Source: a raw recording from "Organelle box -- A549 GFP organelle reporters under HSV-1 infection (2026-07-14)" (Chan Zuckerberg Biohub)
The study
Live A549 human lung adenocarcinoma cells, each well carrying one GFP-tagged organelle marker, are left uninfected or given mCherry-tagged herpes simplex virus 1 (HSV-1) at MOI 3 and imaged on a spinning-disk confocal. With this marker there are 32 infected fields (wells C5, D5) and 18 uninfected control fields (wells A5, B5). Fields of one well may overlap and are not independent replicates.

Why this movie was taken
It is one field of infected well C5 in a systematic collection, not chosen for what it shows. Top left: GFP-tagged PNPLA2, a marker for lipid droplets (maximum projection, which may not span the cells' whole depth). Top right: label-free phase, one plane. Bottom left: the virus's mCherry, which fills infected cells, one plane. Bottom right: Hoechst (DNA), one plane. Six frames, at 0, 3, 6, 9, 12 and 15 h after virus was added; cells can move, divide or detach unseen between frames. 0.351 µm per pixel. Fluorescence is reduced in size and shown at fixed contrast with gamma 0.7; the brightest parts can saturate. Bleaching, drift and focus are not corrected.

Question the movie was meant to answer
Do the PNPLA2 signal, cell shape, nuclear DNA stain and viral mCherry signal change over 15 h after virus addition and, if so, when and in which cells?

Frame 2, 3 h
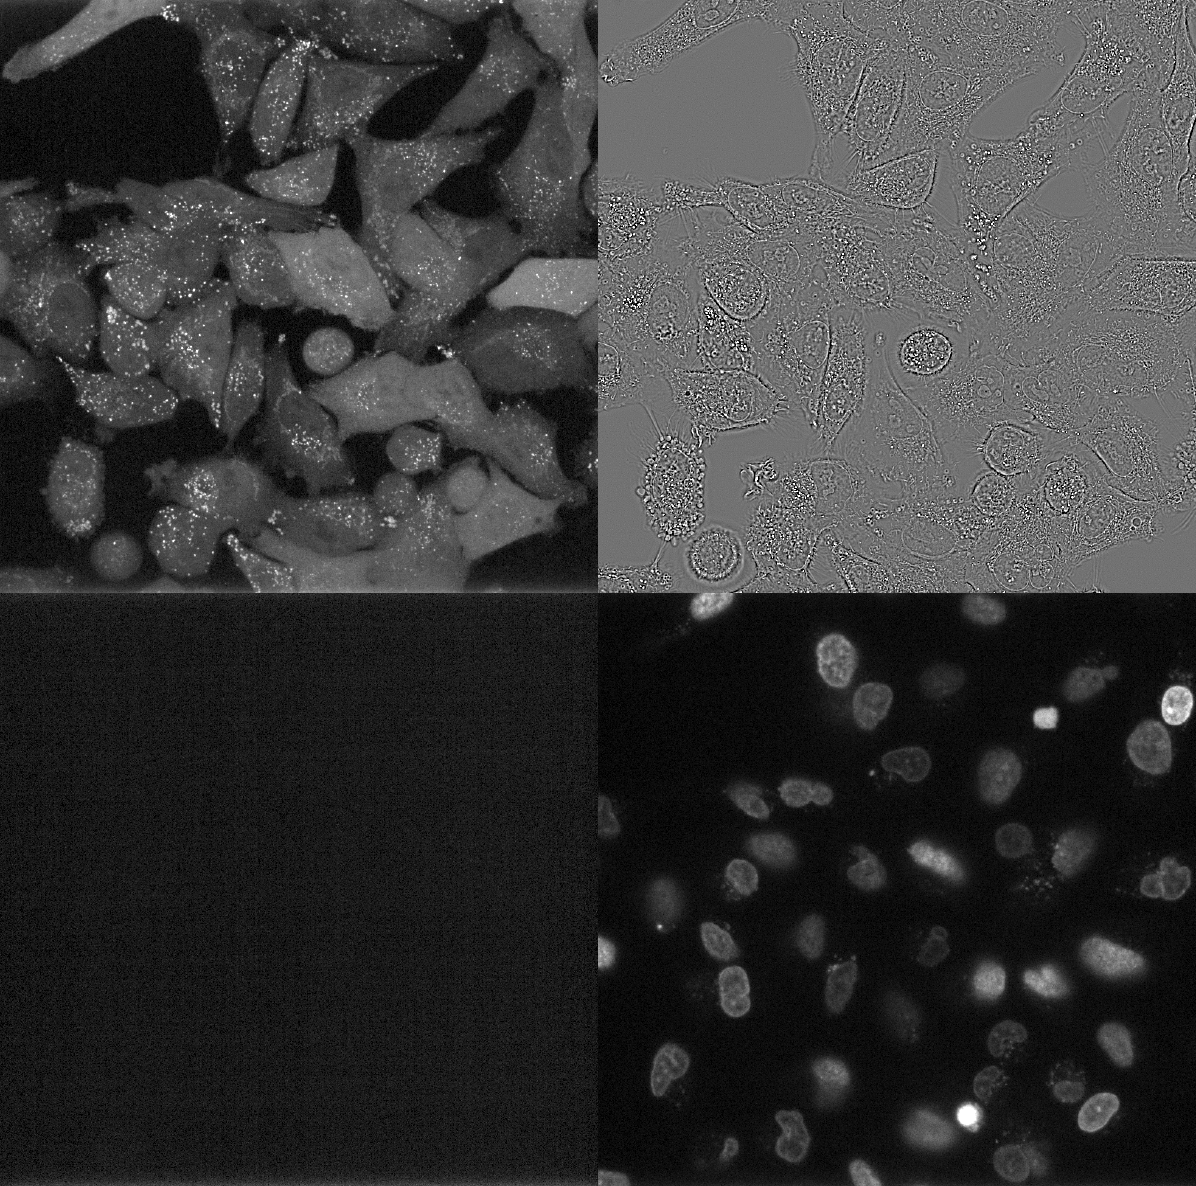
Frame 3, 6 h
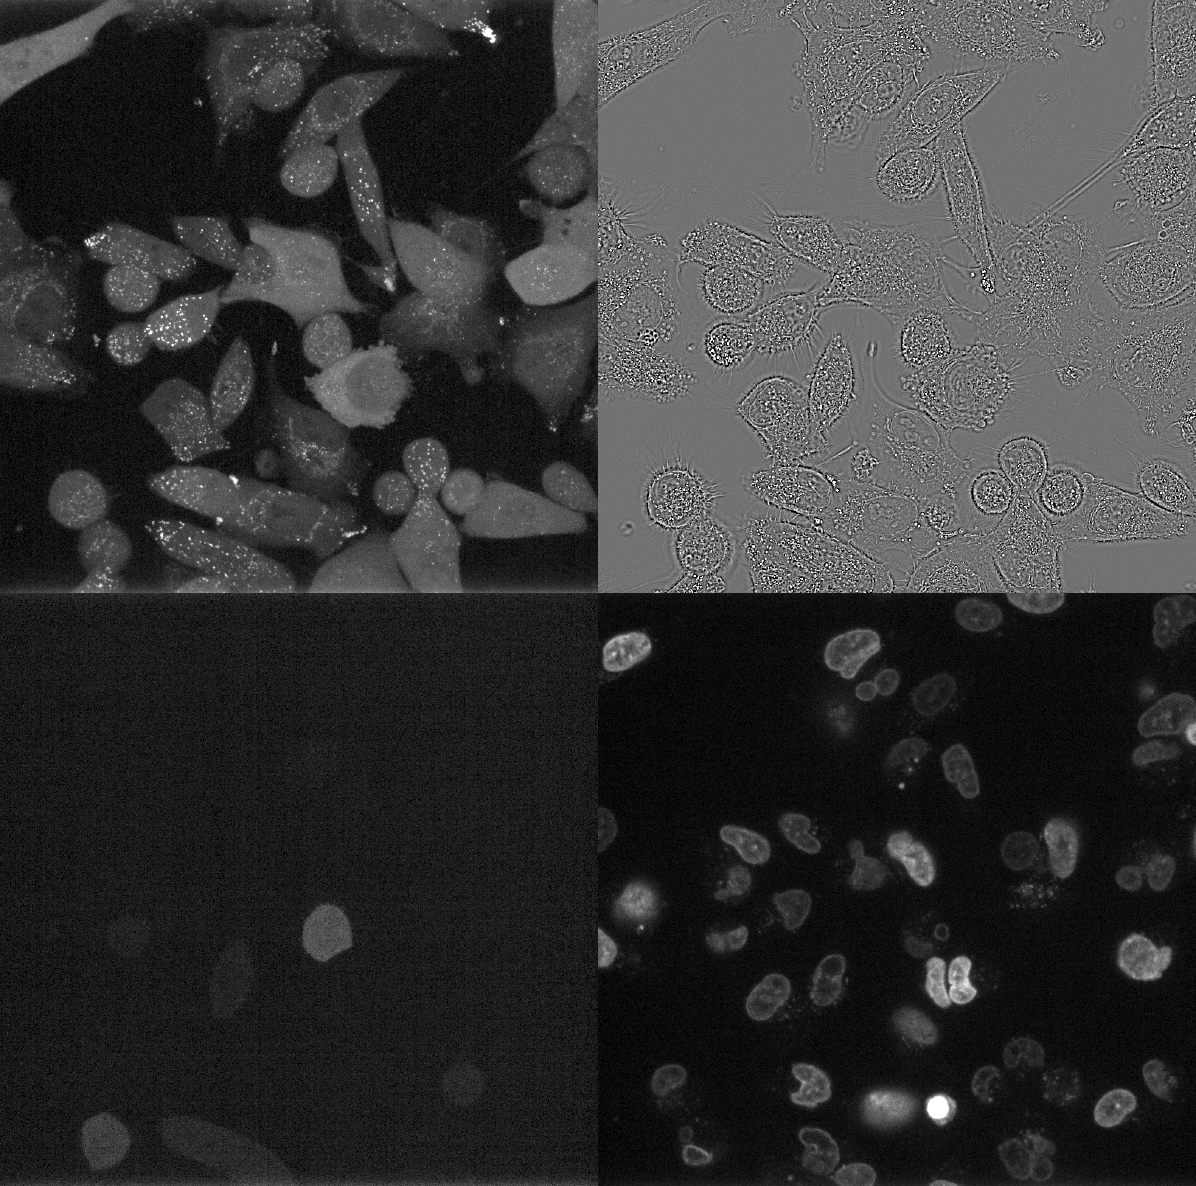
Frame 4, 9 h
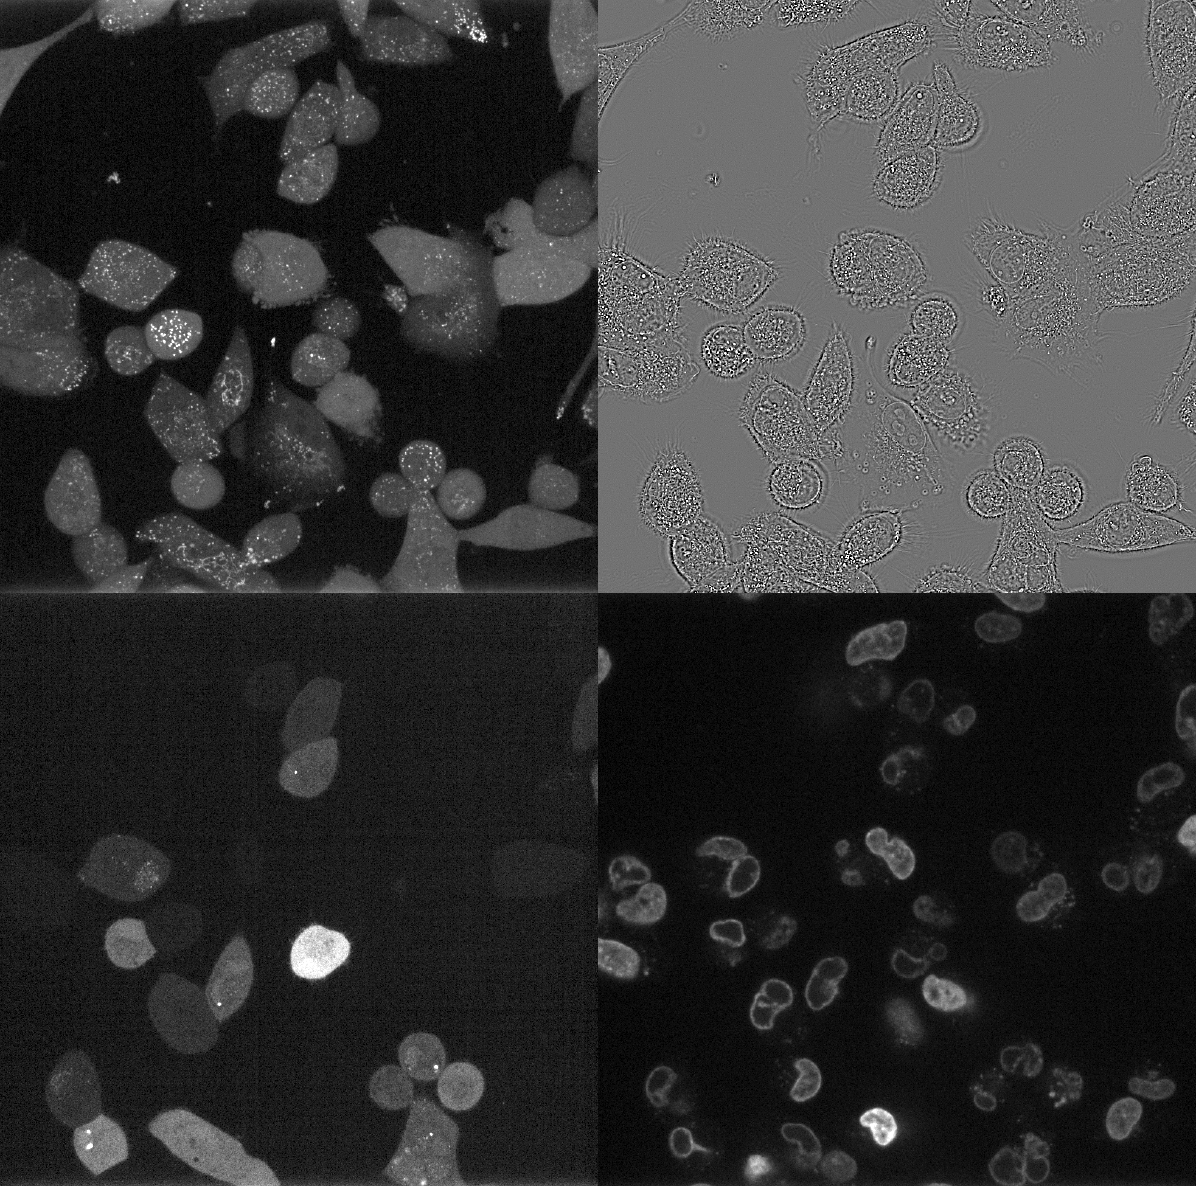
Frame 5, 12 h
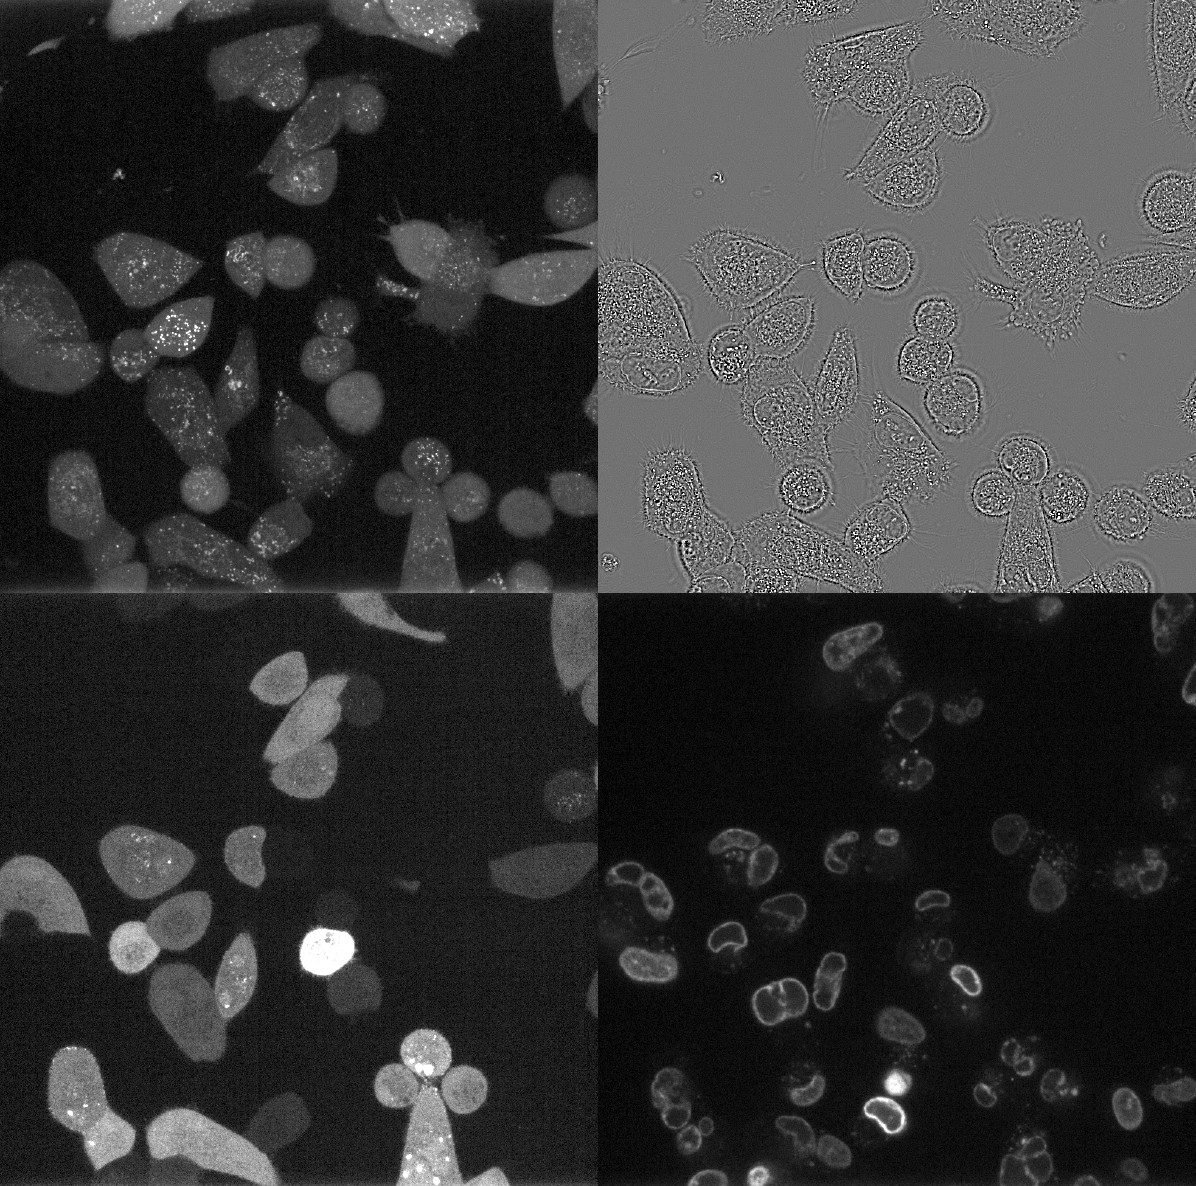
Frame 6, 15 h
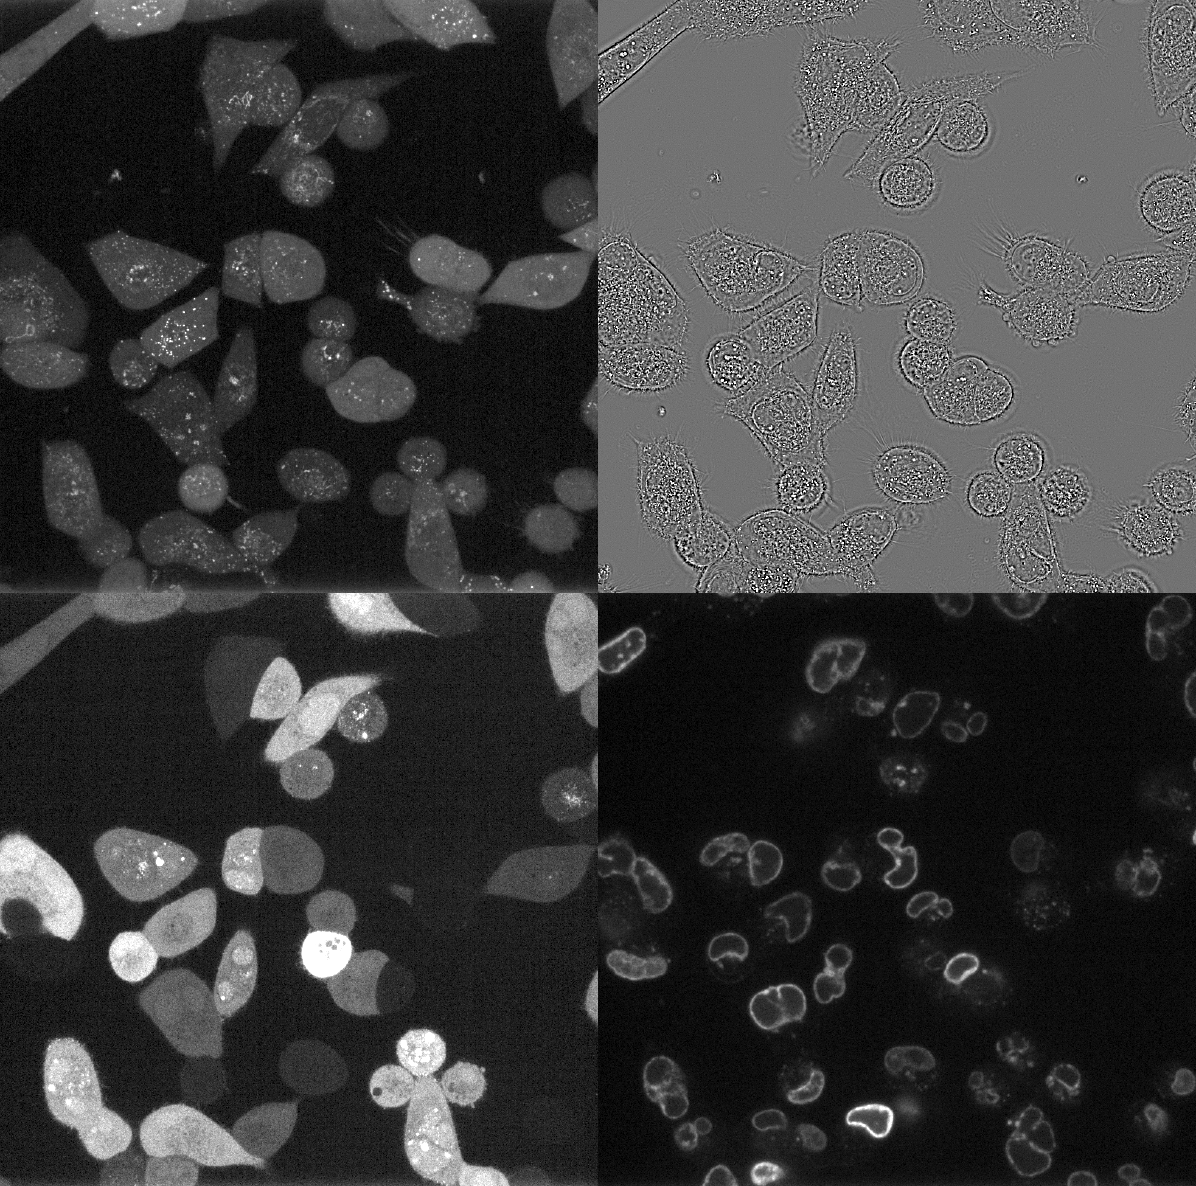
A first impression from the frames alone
MCherry foci fill one nuclear profile, then lie outside it as fewer, larger bodies. Seen: at 9 h many tiny foci lie inside one rimmed nuclear profile. At 12 h many are between or beside the nuclear profiles, and at 15 h the cell holds several larger, brighter foci. Known: HSV-1 capsids assemble in the nucleus and mature in the cytoplasm, and overexpressed fluorescent proteins can also aggregate or collect in lysosomes. Inference: this could be nuclear assemblies leaving and merging in the cytoplasm, or two unrelated populations sampled by one plane. The fusion partner is not stated, and a freely diffusing reporter would not predict intranuclear foci.

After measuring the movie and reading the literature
Viral red specks: largest late body stays nuclear
In one cell infected with a red-tagged herpes virus, fine red specks seen inside a nucleus at 9 h were followed by a few bigger bodies, the largest still inside the nuclear outline at 15 h and one looser cluster outside it, which resembles the known clumping of tagged viral capsid proteins, though the tag's identity is not recorded.

What cannot be tested comes first: the record does not name the mCherry fusion, there is one plane every 3 h, and neither capsid content nor movement between compartments can be measured. Those limits bind every account here.

In the named cell the first reader was right that many tiny foci lie inside one rimmed nucleus at 9 h: eight detected there, none in the other lobe, one in cytoplasm. They were also right that later bodies are fewer and larger. They were wrong that these simply lie outside. At 15 h the largest body, about 7 square micrometres, sits inside the right-hand Hoechst rim (rim peaks x152 and x183, saturated mCherry x156-162). The second largest, a granular cluster, is indeed outside, between the lobes. At 12 h foci are also in the left lobe. A nucleus emptying into the cytoplasm is therefore not shown; retention with a second outside population fits better.

Four infected movies gave 45 real bodies at 15 h after I removed 27 cell-edge detections: 20 inside a nuclear rim, 12 on it, 10 outside and 3 unclear. In this field, however, more were outside than inside (5 against 3 of 12). The scoring was by eye and unblinded, and a cruder automatic count leaned the other way. A control movie gave none. The fine-to-large nuclear sequence was seen in only 4 of 9 cells with nuclear bodies; the others lacked a clear fine stage. It is a recurring behaviour, not a rule.

The likeliest cause, inferred and not tested, is aggregation of a tagged viral structural protein. PMC3432071 describes tagged VP26 passing from single to grainy to aggregated nuclear patterns. PMC3069030 describes nuclear and cytoplasmic capsid particles together. What remains new is only the unidentified reporter in live A549 cells. Free mCherry or a non-capsid fusion aggregating remains possible.

Could the imaging have made it? The foci are real: absent from the control. mCherry and Hoechst are single planes, not projections, so overlap in z from projection is not the cause, although optical blur is. A focus change could make foci appear to move between lobes or compartments, and could mimic fewer, larger bodies. Saturation and gamma enlarge bright bodies and prevent a mass balance. Automatic mCherry-Hoechst registration failed twice; one nucleus of nine gave a stable offset near 1 px, smaller than the roughly 4 px between the body and the rim peak.

This is a known kind of behaviour; naming the construct would largely settle it.

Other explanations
1. Nuclear assemblies leave the nucleus and merge in cytoplasm (first reader): about 10%. For: a cluster outside at 12-15 h; 10 of 45 bodies outside. Against: the largest body is inside, and no transfer was seen. Some exit alongside nuclear retention is not excluded.
2. Two populations sampled by one plane: not exclusive of the best explanation; about 50% that it accounts for much of the apparent change. For: inside and outside bodies coexist; the left lobe has foci at 12 h but none at 9 h; in D5_5 545,310 foci outside the rim from 9 h are followed by one large body outside at 15 h; nuclei come in and out of focus, as in C5_7 45,398.
3. Free mCherry or a non-capsid fusion aggregating or entering replication compartments: about 25%. For: diffuse cell-filling signal and mCherry-bright nuclear interiors. Against: discrete small foci at 9 h in one nucleus.
4. Lysosomal or autofluorescent material: unlikely for nuclear bodies (about 3%), open for the between-lobe cluster, near Hoechst-positive puncta. GFP there is 1.00x the cell median, against bleed-through.
5. Noise or display artefact as the source of the foci: under 2%; control gave none.

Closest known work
Nearest: PMC3432071 (opened, passages read). Tagged-VP26 HSV-1; fixed cells at 4-12 h classed none/single/grainy/aggregate; nuclear aggregates depend on tag, cell type and progression, contain capsid proteins and impair egress. Same: fine nuclear foci and large nuclear bodies late. Differs: known construct, fixed Vero/HeLa/RPE cells, MOI 10. Left as new: only that an unidentified mCherry HSV-1 shows similar bodies in live A549 cells followed every 3 h.
PMC3069030 (opened): VP26-GFP in nuclei with outgoing cytoplasmic particles that seldom overlap LAMP2. Same: both compartments hold foci. Differs: about egress, not coarsening.
PMC12716837 (opened): eYFP-VP26 nuclear and cytoplasmic puncta at 16 h, fixed time.
PMC2913958 (abstract only): VP26 mutation with nuclear capsid aggregation.
PMC8123221 (abstract only): ICP4 and liquid-like replication compartments, a rival.

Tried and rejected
Field-wide automatic inside/outside counts gave more foci outside than inside nuclei (main 15 h: 12 in, 15 rim, 78 out; D5_5 18, 9, 44; C5_7 7, 8, 35; D5_4 9, 1, 54). That runs against a mainly nuclear reading. I did not rely on it because its masks miss many nuclei and cell edges are detected (27 of 72 in the related a check detector), but it has not been re-run with corrected masks. By-eye scoring replaced it and is subjective. Mask fitting at 15 h, ray enclosure at rim-touching bodies, and mCherry-Hoechst shift scans failed. DNA in bodies: Hoechst exceeds the ring median in some but not all; rim proximity explains this equally, so not claimed.

